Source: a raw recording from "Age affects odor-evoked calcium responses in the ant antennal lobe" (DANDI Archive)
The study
The authors image calcium in the antennal lobe of living clonal raider ants (Ooceraea biroi) and ask whether odour coding differs between young, nurse-like ants (about two weeks old) and older, forager-like ants (about two months old). Ants receive five general odorants, two alarm pheromones or paraffin oil solvent; odorants are at 3% or 48%.

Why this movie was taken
It is one of many trials, not chosen for what it shows. A 60-day-old clonal line B worker receives 48% 4-methyl-3-heptanol (alarm pheromone), triggered from 2.4 to 7.4 s; arrival at the ant may be later. GCaMP6s reports calcium in Orco-positive olfactory sensory axons in the glomeruli. Right antennal lobe, two-photon; up is lateral, right anterior, per the record. Top: mean of four planes 25-70 µm deep; bottom: 85-130 µm. Left: fluorescence, contrast set per row. Right: dF/F against the first three volumes (dark grey no change, brighter a rise, black a fall). 40 volumes, 1.21 s apart, 0 to 47.18 s; 0.385 µm pixels. Only 8 of 33 planes are used, so some glomeruli are missed. Planes are aligned in x and y only; depth shifts can cause mottling or flicker, and bleaching can cause slow dimming.

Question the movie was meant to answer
Does calcium in the antennal lobe change around this odour in an older ant, and if so where, when and in which direction?

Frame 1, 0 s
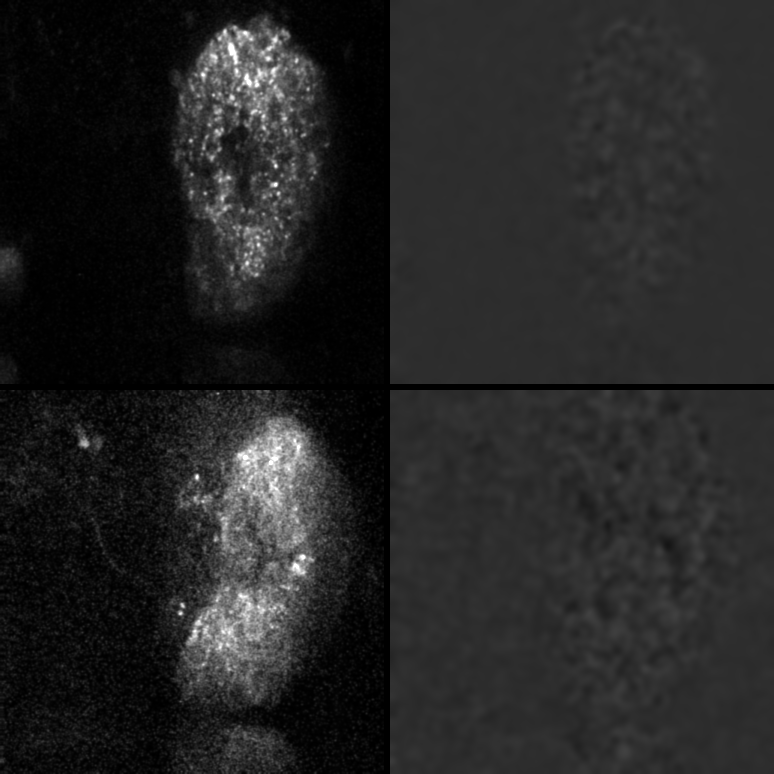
The right antennal lobe is the ant's first olfactory relay. Sensory neurons in the antenna carry odorant receptors partnered with Orco, and their axons end here in glomeruli. In ants generally, axons sharing a receptor are thought to converge on the same glomerulus, so an odour becomes a spatial pattern of active glomeruli. Binding depolarises the neuron, spikes reach its terminals, and calcium entry drives transmitter release onto projection neurons and local interneurons. GCaMP6s sits only in the sensory axons, so this movie reports input to the lobe, not its output.

The experiment asks which inputs an alarm pheromone at high concentration recruits in an older, forager-age worker, and whether calcium rises or falls.

For now the lobe is at rest, before the odour trigger. Resting GCaMP6s fills the shallow planes as densely packed puncta, probably axon branches and terminals, around a dim core that is probably poor in labelled axons. Deeper, the labelled neuropil forms a lateral and a medial mass with a dimmer waist between them. This brightness reflects sensor amount and axon density as well as calcium, so brighter areas need not be more active. The dF/F is nearly uniform, with only fine mottling, but this volume belongs to the baseline, so its flatness cannot exclude steady spontaneous firing.

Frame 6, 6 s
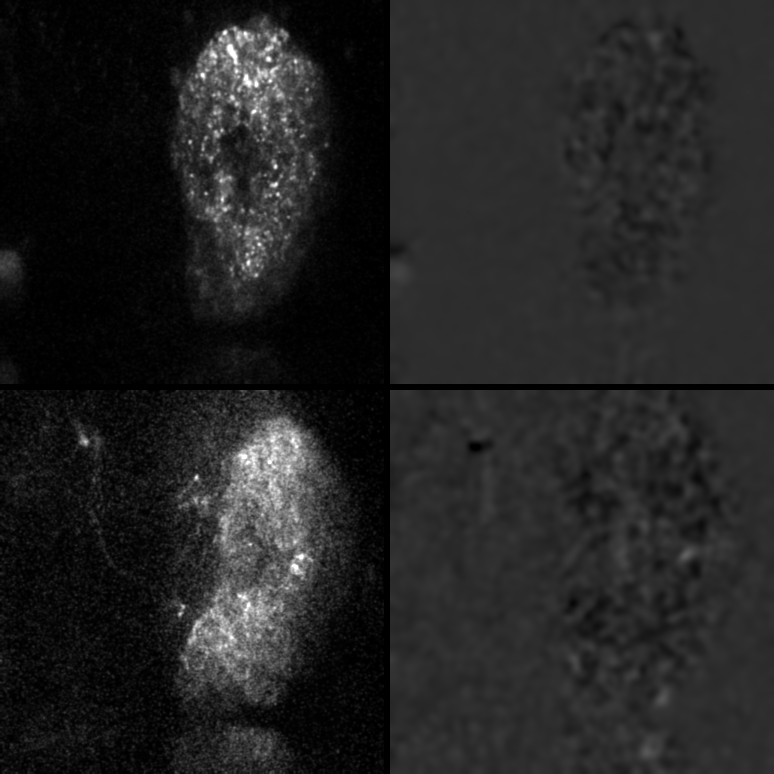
The pheromone has probably just begun to drive a few groups of sensory axons. Between 5 and 6 s, about 3.6 s after the trigger, signal starts to rise at three compact deep sites: the medial edge of the lobe (fluorescence about 30% above its pre-odour level), the tissue facing it across the medial gap (about 25%) and, more faintly, the anterior side of the waist. The first two already exceed the scatter elsewhere in the deep neuropil, but one volume cannot yet separate calcium from movement. Receptor activation, spike conduction and GCaMP6s reporting together should take about a second or less, so most of the delay is probably the odour travelling to the antenna.

At the same time both depths become more mottled and about 3% darker on average. This could reflect less spontaneous input, but small tissue movement explains it better: posterior to the lobe, an isolated bright spot dims while the thin process running from it becomes easier to see, and a body at the posterior edge shows adjacent loss and gain. Bleaching may add to the dimming, so this broad fall is not good evidence of inhibition. A real response should grow at the compact sites and later recover.

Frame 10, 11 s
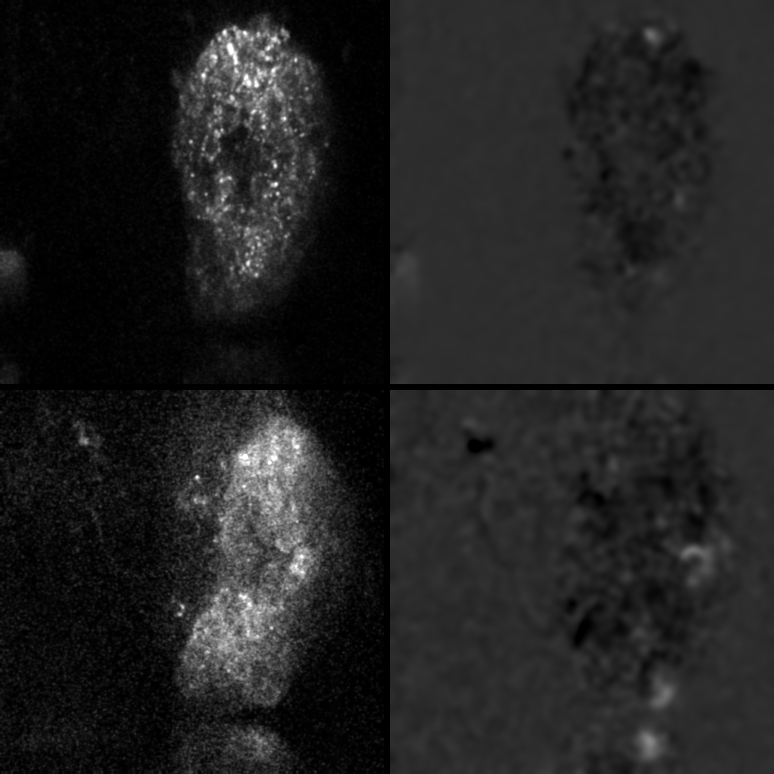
Calcium is probably rising in the terminals of a few groups of receptor axons, the first sign of alarm pheromone input to the lobe. From 6 to 11 s, fluorescence at the medial edge climbs to about 80-90% above its pre-odour level and in the tissue across the gap to about 60%; the change map understates both because it damps dim tissue. Each site is compact, about 8 µm across. The anterior side of the waist brightens as a curved rim, by about half along the rim, and a small spot at the lateral pole of the shallow planes rises by about 20%.

Movement explains this less well. The shallow puncta keep their arrangement over these seconds, and in another trial of this odour on the same ant the medial-edge and across-gap sites rise again, starting within one to three volumes of the timing here. With the related ketone pheromone, delivered to the same ant in the same way, neither of that pair rises, so an air puff alone is an unlikely cause, although no solvent trial was available. The paired sites lie on either side of the midline, so the far tissue may be the other antennal lobe receiving matching input.

The isolated posterior spot darkens further and the surrounding neuropil loses signal, so some depth shift and perhaps bleaching also act. The anterior rim is the least certain of the three deep rises. A fall back toward baseline while the posterior spot stays dim would favour calcium; continued growth would favour drift.

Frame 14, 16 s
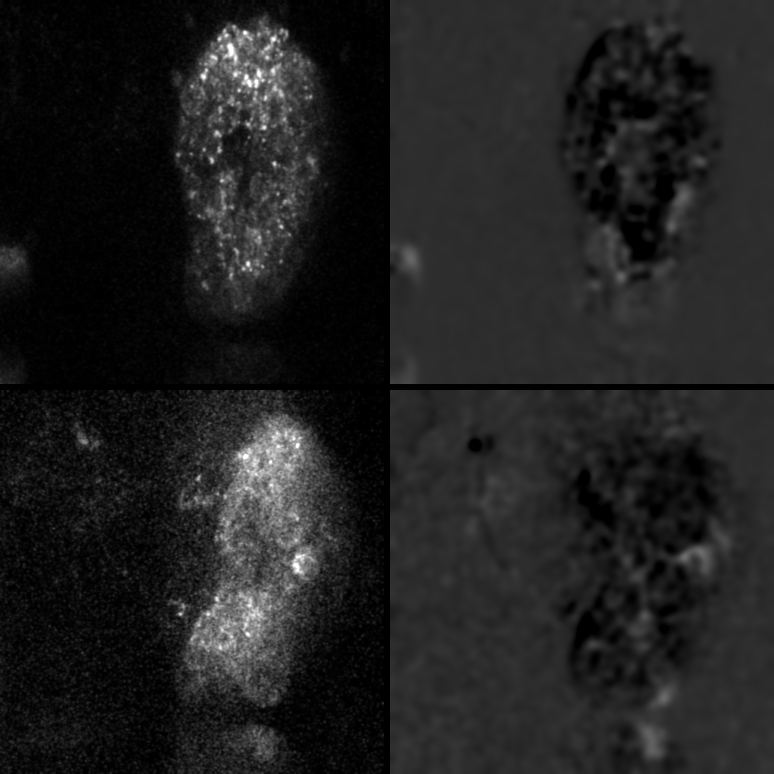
The lobe moves abruptly between 15 and 16 s, while the activated axon groups begin to recover. From 11 to 15 s the neuropil only dims gradually. Then, within one volume, the share of the shallow neuropil that has lost more than a fifth of its signal jumps from about 6% to 28%, while patches at its medial end and anterior flank brighten. The puncta themselves are rearranged and the dim core changes shape, as expected if different axon branches enter the sampled planes. Widespread inhibition of the axons would dim puncta in place, not rearrange them. The ant may have contracted muscles or shifted its brain, but whether the pheromone provoked this cannot be told from one trial.

The rise across the medial gap has fallen from about 60% to 40% above its pre-odour level, starting before the jump, and the medial-edge rise drops from about 90% at 13 s to just under 60%. Two separate tissues weakening together fits calcium clearing as the odour leaves, although the jump may exaggerate the last step. The deep anterior rise stays near its peak about 8 s after the trigger ended and now outlines a ring. In a trial with the related ketone, a glomerulus at nearly the same place in this ant responds as a filled disc with a bright rim, so this ring is probably a responding glomerulus, perhaps brought further into view by the movement.

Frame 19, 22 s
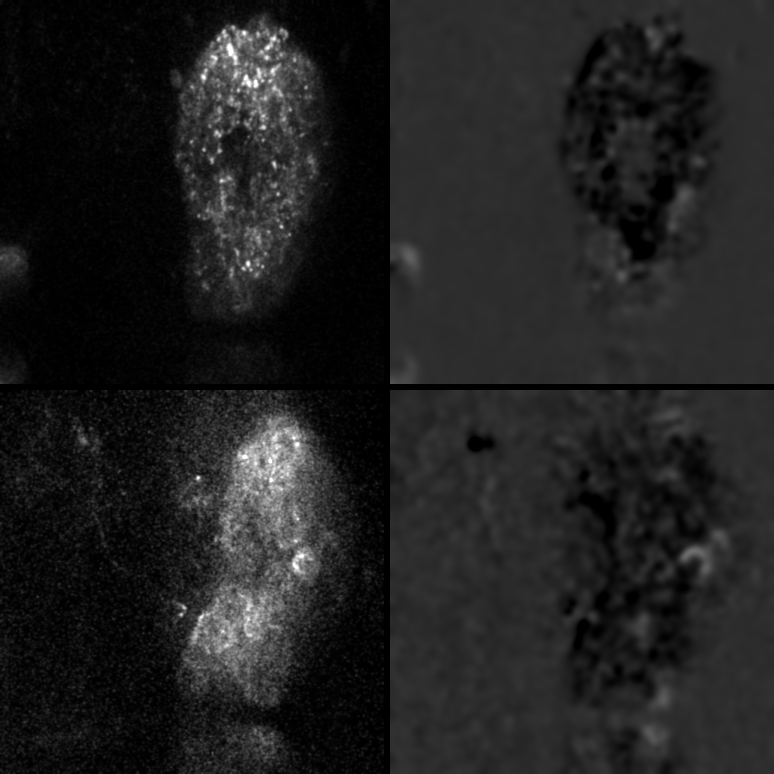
The activated axon groups continue to recover while the shallow lobe stays displaced. At 21-23 s the medial edge is still roughly 45% above its pre-odour level and the tissue across the gap about 20-25%, both well below their values at 11 s. The posterior spot remains dim and the shallow puncta keep essentially the arrangement they took up by 16 s. The recovery therefore does not come from the tissue moving back, so these two sites pass the test set at 11 s and calcium becomes the better explanation for them.

The deep anterior ring keeps its shape and its rise of about 50% nearly 15 s after the trigger ended. GCaMP6s signals usually decay within a few seconds once calcium falls, so such slow courses suggest lingering odour or prolonged firing. They are not unusual here: in other trials with these pheromones, compact rises took about 10-20 s from peak to fall by half. The ring is thus compatible with a slow response, but displacement could help to hold it in view.

The patchwork of loss and gain around the shallow puncta stays fixed, which supports a lasting displacement, probably with slow bleaching, over a passing inhibition of the axons.

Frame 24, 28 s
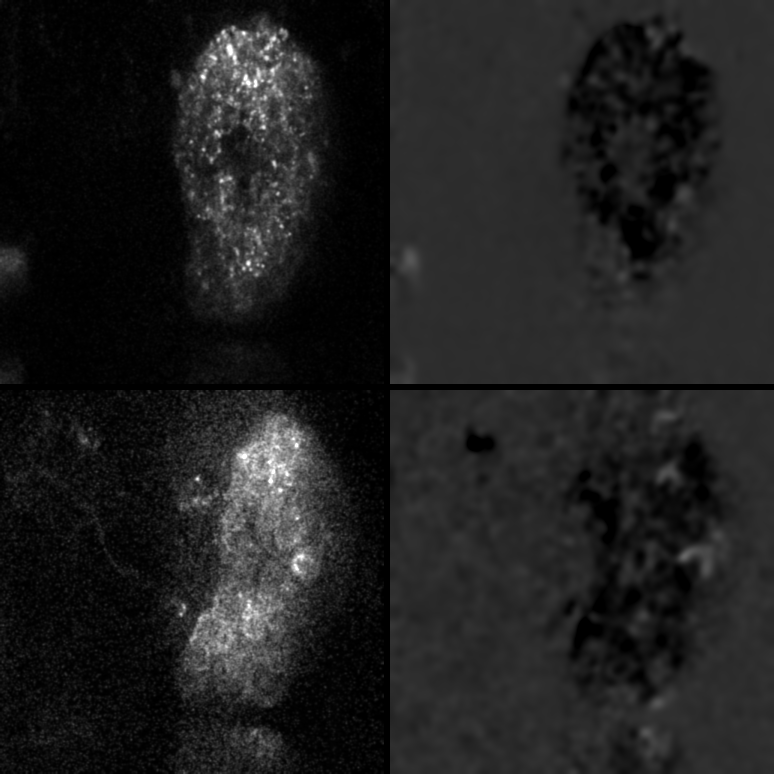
Input to the responding glomeruli is waning, while slow movement continues within the deep neuropil. The medial edge is now about 20% above its pre-odour level and the tissue across the gap about 15%, each around a quarter of its peak. The deep anterior rise also begins to fall, from about 50% to under 40%, although the ring remains visible in fluorescence. A late decline at the same time as the other two fits slow calcium clearing, with the ring itself probably marking how the glomerulus's axons are arranged.

A small patch in the anterior part of the lateral mass, faint at 22 s, strengthens by about 24-25 s and persists as bright puncta become visible there. Calcium entering one group of receptor axons could look like this, but it strengthens over 16 s after the trigger ended. Meanwhile the posterior-edge losses of the deep neuropil deepen, so different axon terminals are probably entering the sampled depth. Unlike the earlier compact rises, this patch is better explained by movement.

In the shallow planes the puncta stay in place while the rises on the anterior flank and at the medial end fade, consistent with bleaching or slight drift.

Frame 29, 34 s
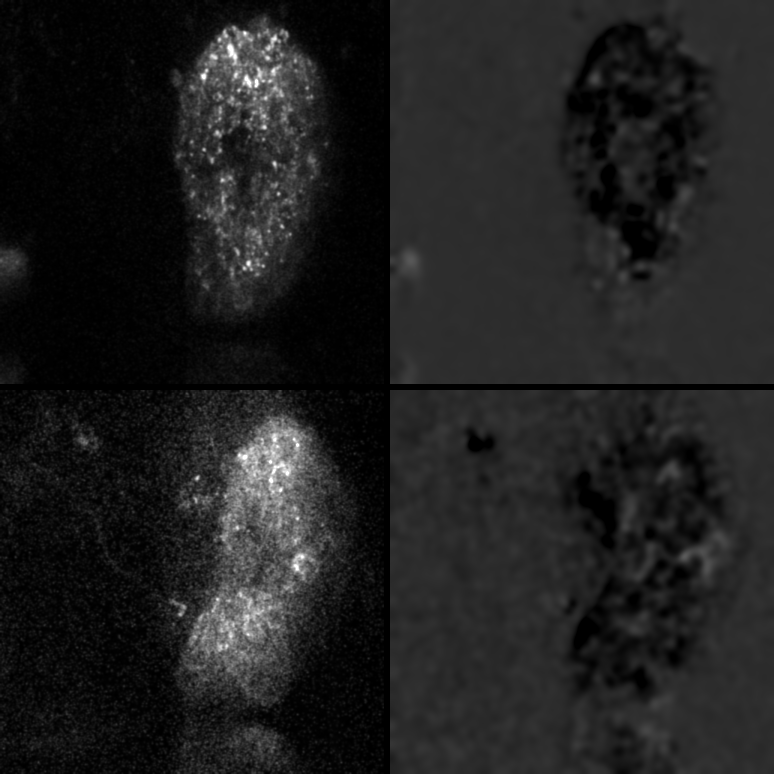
The sensory axons show no new response, now almost 27 s after the trigger ended, and the earlier one is nearly over at two of its three deep sites. The medial edge is roughly 20% above its pre-odour level and the tissue across the gap within about 10% of it, while the posterior spot stays dim. The anterior ring becomes less clearly outlined, but its rise of about 30-40% persists, so that glomerulus, if it is responding, recovers more slowly or is still held in view by displacement. The lateral-mass patch does not recover, as expected for displaced tissue.

The shallow puncta hold their arrangement, with only modest reshuffling of loss among them, so the axon branches in view are largely the same. In the deep neuropil, a thin curved rise appears at the waist from about 31 s beside existing loss, and a narrow streak borders the posterior loss of the lateral mass. Edges paired with loss suggest glomerular borders shifting slightly through the sampled planes; calcium entering a whole glomerulus's terminals should fill it more evenly.

The posterior process comes and goes between neighbouring volumes while its spot stays dim, so its visibility reports small depth jitter.

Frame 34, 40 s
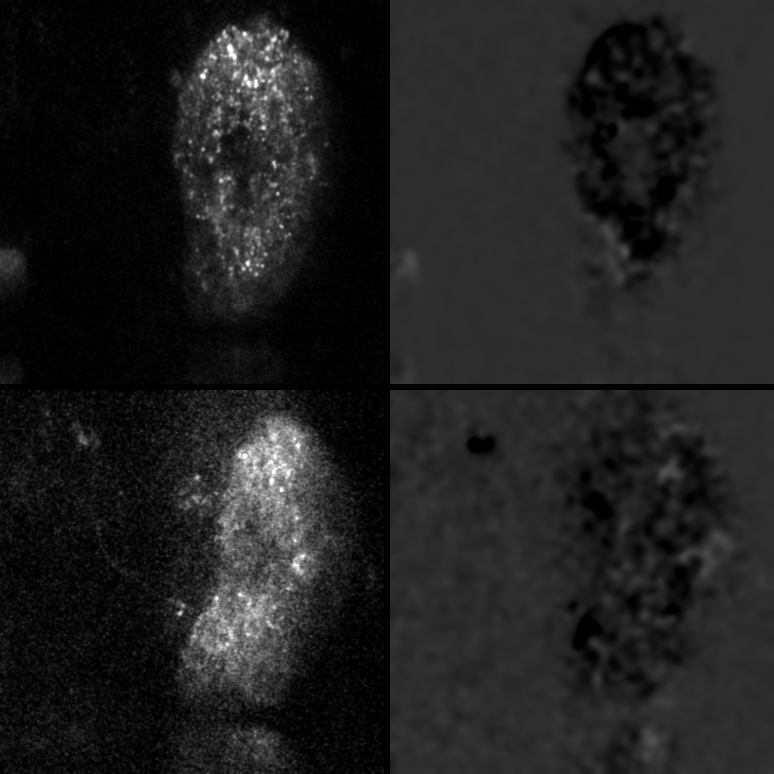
The lobe shows no new odour-like sensory input, about 33 s after the trigger ended, and the earlier deep responses are mostly spent. The medial edge and the tissue across the gap sit only about 15% above their pre-odour levels, within a few volumes' scatter. The deep anterior rise is thinner and weaker, down to about 25% along its rim from about 50% at 22 s. This late decline could be slow calcium clearing, as the matching glomerulus showed after the ketone, but displacement may contribute because loss borders the rim on its medial and posterior sides.

The curved rise at the waist fades almost immediately and the streak beside the posterior loss comes and goes between volumes, so both are within the flicker that depth jitter can produce. The posterior loss in the lateral mass shrinks unevenly, more likely because labelled axons are moving back into the sampled planes than because they are recovering from inhibition. The compact patch in the lateral mass persists, still unlike a transient response.

In the shallow planes, the puncta keep their arrangement while the loss spreads slightly in the lateral half, consistent with bleaching plus residual displacement.

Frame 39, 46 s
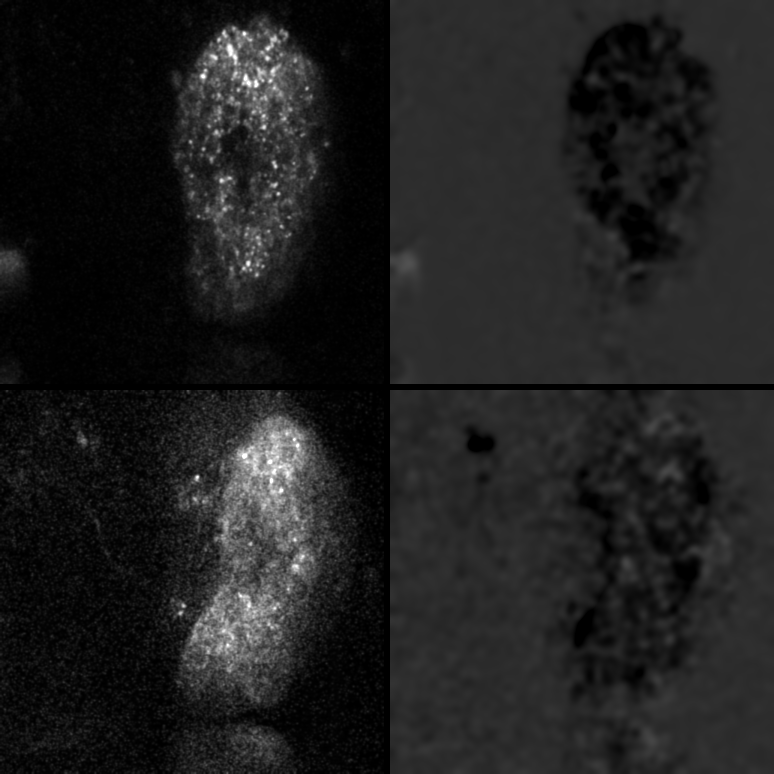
The responding axon groups have almost returned to rest, now nearly 39 s after the trigger ended. The medial edge, the tissue across the gap and the anterior rim are each within about 10% of their pre-odour levels, while the posterior spot is still about half as bright as at the start. Sites that rose soon after the odour have recovered even though some of the tissue has not returned, which favours calcium over movement, most clearly for the medial pair.

The shallow puncta shift partly back toward their arrangement before 16 s, from about 44 s, as the loss around them lightens modestly and the small rise at their medial end fades. Bleaching would not reverse this way, so displacement accounts for part of the shallow loss. In the deep neuropil, faint arcs at the lateral pole disappear and return, as expected from jitter, and the lateral-mass patch and the narrowed posterior loss persist, unlike a brief odour response.

Few responding sites are what earlier work on this species would predict, since alarm pheromones activated only a few glomeruli. Sparse sampling, plane averaging and movement could still hide others.

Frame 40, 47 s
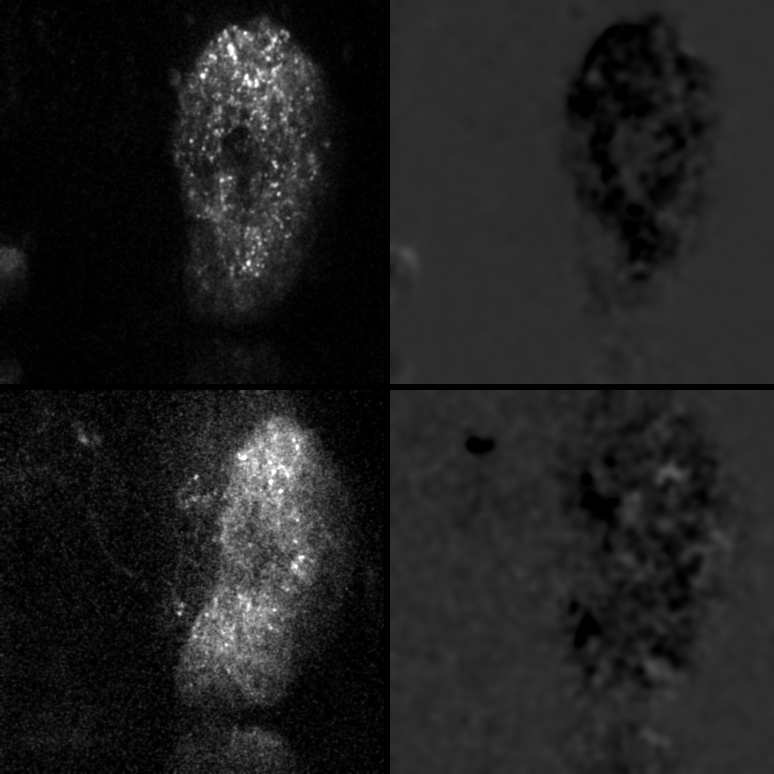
The lobe probably makes one more small shift or tilt in the final volume, rather than receiving new sensory input. In the deep neuropil, loss widens along the posterior edge of the lateral mass as it shrinks along the anterior edge, while small rises replace loss at the medial end, away from the site that responded earlier. Opposite changes on opposite flanks within about 1.2 s fit labelled axons moving through the sampled planes better than calcium changing in several glomeruli at once, but the change is only slightly larger than the usual difference between volumes. The body posterior to the lobe also changes outline in the shallow planes, so the disturbance is not confined to sensory axons.

The lateral-mass patch sharpens, but a single volume cannot separate this from jitter. The average shallow loss hardly changes, and the puncta remain closer to their arrangement before 16 s than they were at 40 s.

The trial ends with the medial edge and the tissue across the gap within about 10% of their pre-odour levels, after rises that began at about 6 s and peaked at 10-11 s. These are probably the axons' response to the pheromone; the anterior ring is a likely but less certain third site.

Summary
Orco-positive sensory neurons carry odour information from the antenna into glomeruli of the antennal lobe. Calcium entering their terminals drives transmitter release, and GCaMP6s reports that input. At 0 s the axons formed a shallow field of puncta and two deep masses. At about 6 s, 3.6 s after the trigger, small rises began at the lobe's medial edge, in tissue across the medial gap and at the deep anterior waist. By 10-11 s the medial edge was about 80-90% above its pre-odour level and the far tissue about 60%. Both then declined, falling by half over roughly 10-16 s, and were within about 10% of the starting level by 46-47 s. The anterior rise held near 50% along its rim until about 22 s and faded later.

The lobe also moved. Between 15 and 16 s the shallow puncta were abruptly rearranged, and they drifted partly back by about 44-47 s. Widespread loss built up, probably from displacement and bleaching. A lateral-mass patch emerged at about 22-25 s and lasted to the end, more like displaced tissue than a response.

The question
Yes, probably: calcium rises in a few compact places after the odour. The best case is the pair of deep sites at the lobe's medial edge and across the gap, which rise from about 6 s, peak at 10-11 s and recover while other tissue stays displaced. The same pair rises in a second trial of this odour on this ant, a similarly placed pair rises in another old ant, and neither of this ant's two sites rises in its trial with the related ketone. The anterior waist is a likely third site: a glomerulus at nearly the same place responded strongly to the ketone, but here its curved rim lies beside loss and movement contributes. Widespread darkening is not good evidence of inhibition. No solvent trial was available for comparison, and one older ant cannot show an effect of age.

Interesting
1. At 11 s, the medial-edge rise and the rise across the gap face each other and follow similar time courses. If that tissue is the other antennal lobe, matching glomeruli received input together, as when odour reaches both antennae. Moderate confidence in the paired response, lower in the identity of the far tissue. Image both lobes with full depth sampling and repeated odour and solvent trials, and stimulate one antenna at a time.

2. At 28 s, the anterior site has a bright rim around a dimmer centre. Sensory terminals may concentrate in the glomerulus's outer layer, as stained receptor axons do in honeybees [PMC4148592], though a tangle of axons could look similar. Moderate confidence in the ring, low in its meaning. Label synapses and sensory axons in fixed lobes, and reconstruct the glomerulus.

3. The lobe shifted abruptly about 8 s after the odour trigger ended. This could be an alarm-related motor act or spontaneous movement; in behaving ants this pheromone first attracts and then repels [PMC9941220]. Moderate to high confidence in movement, very low in a pheromone cause. Film the antennae and body during imaging, and compare movement timing across pheromone, general odorant and solvent trials.

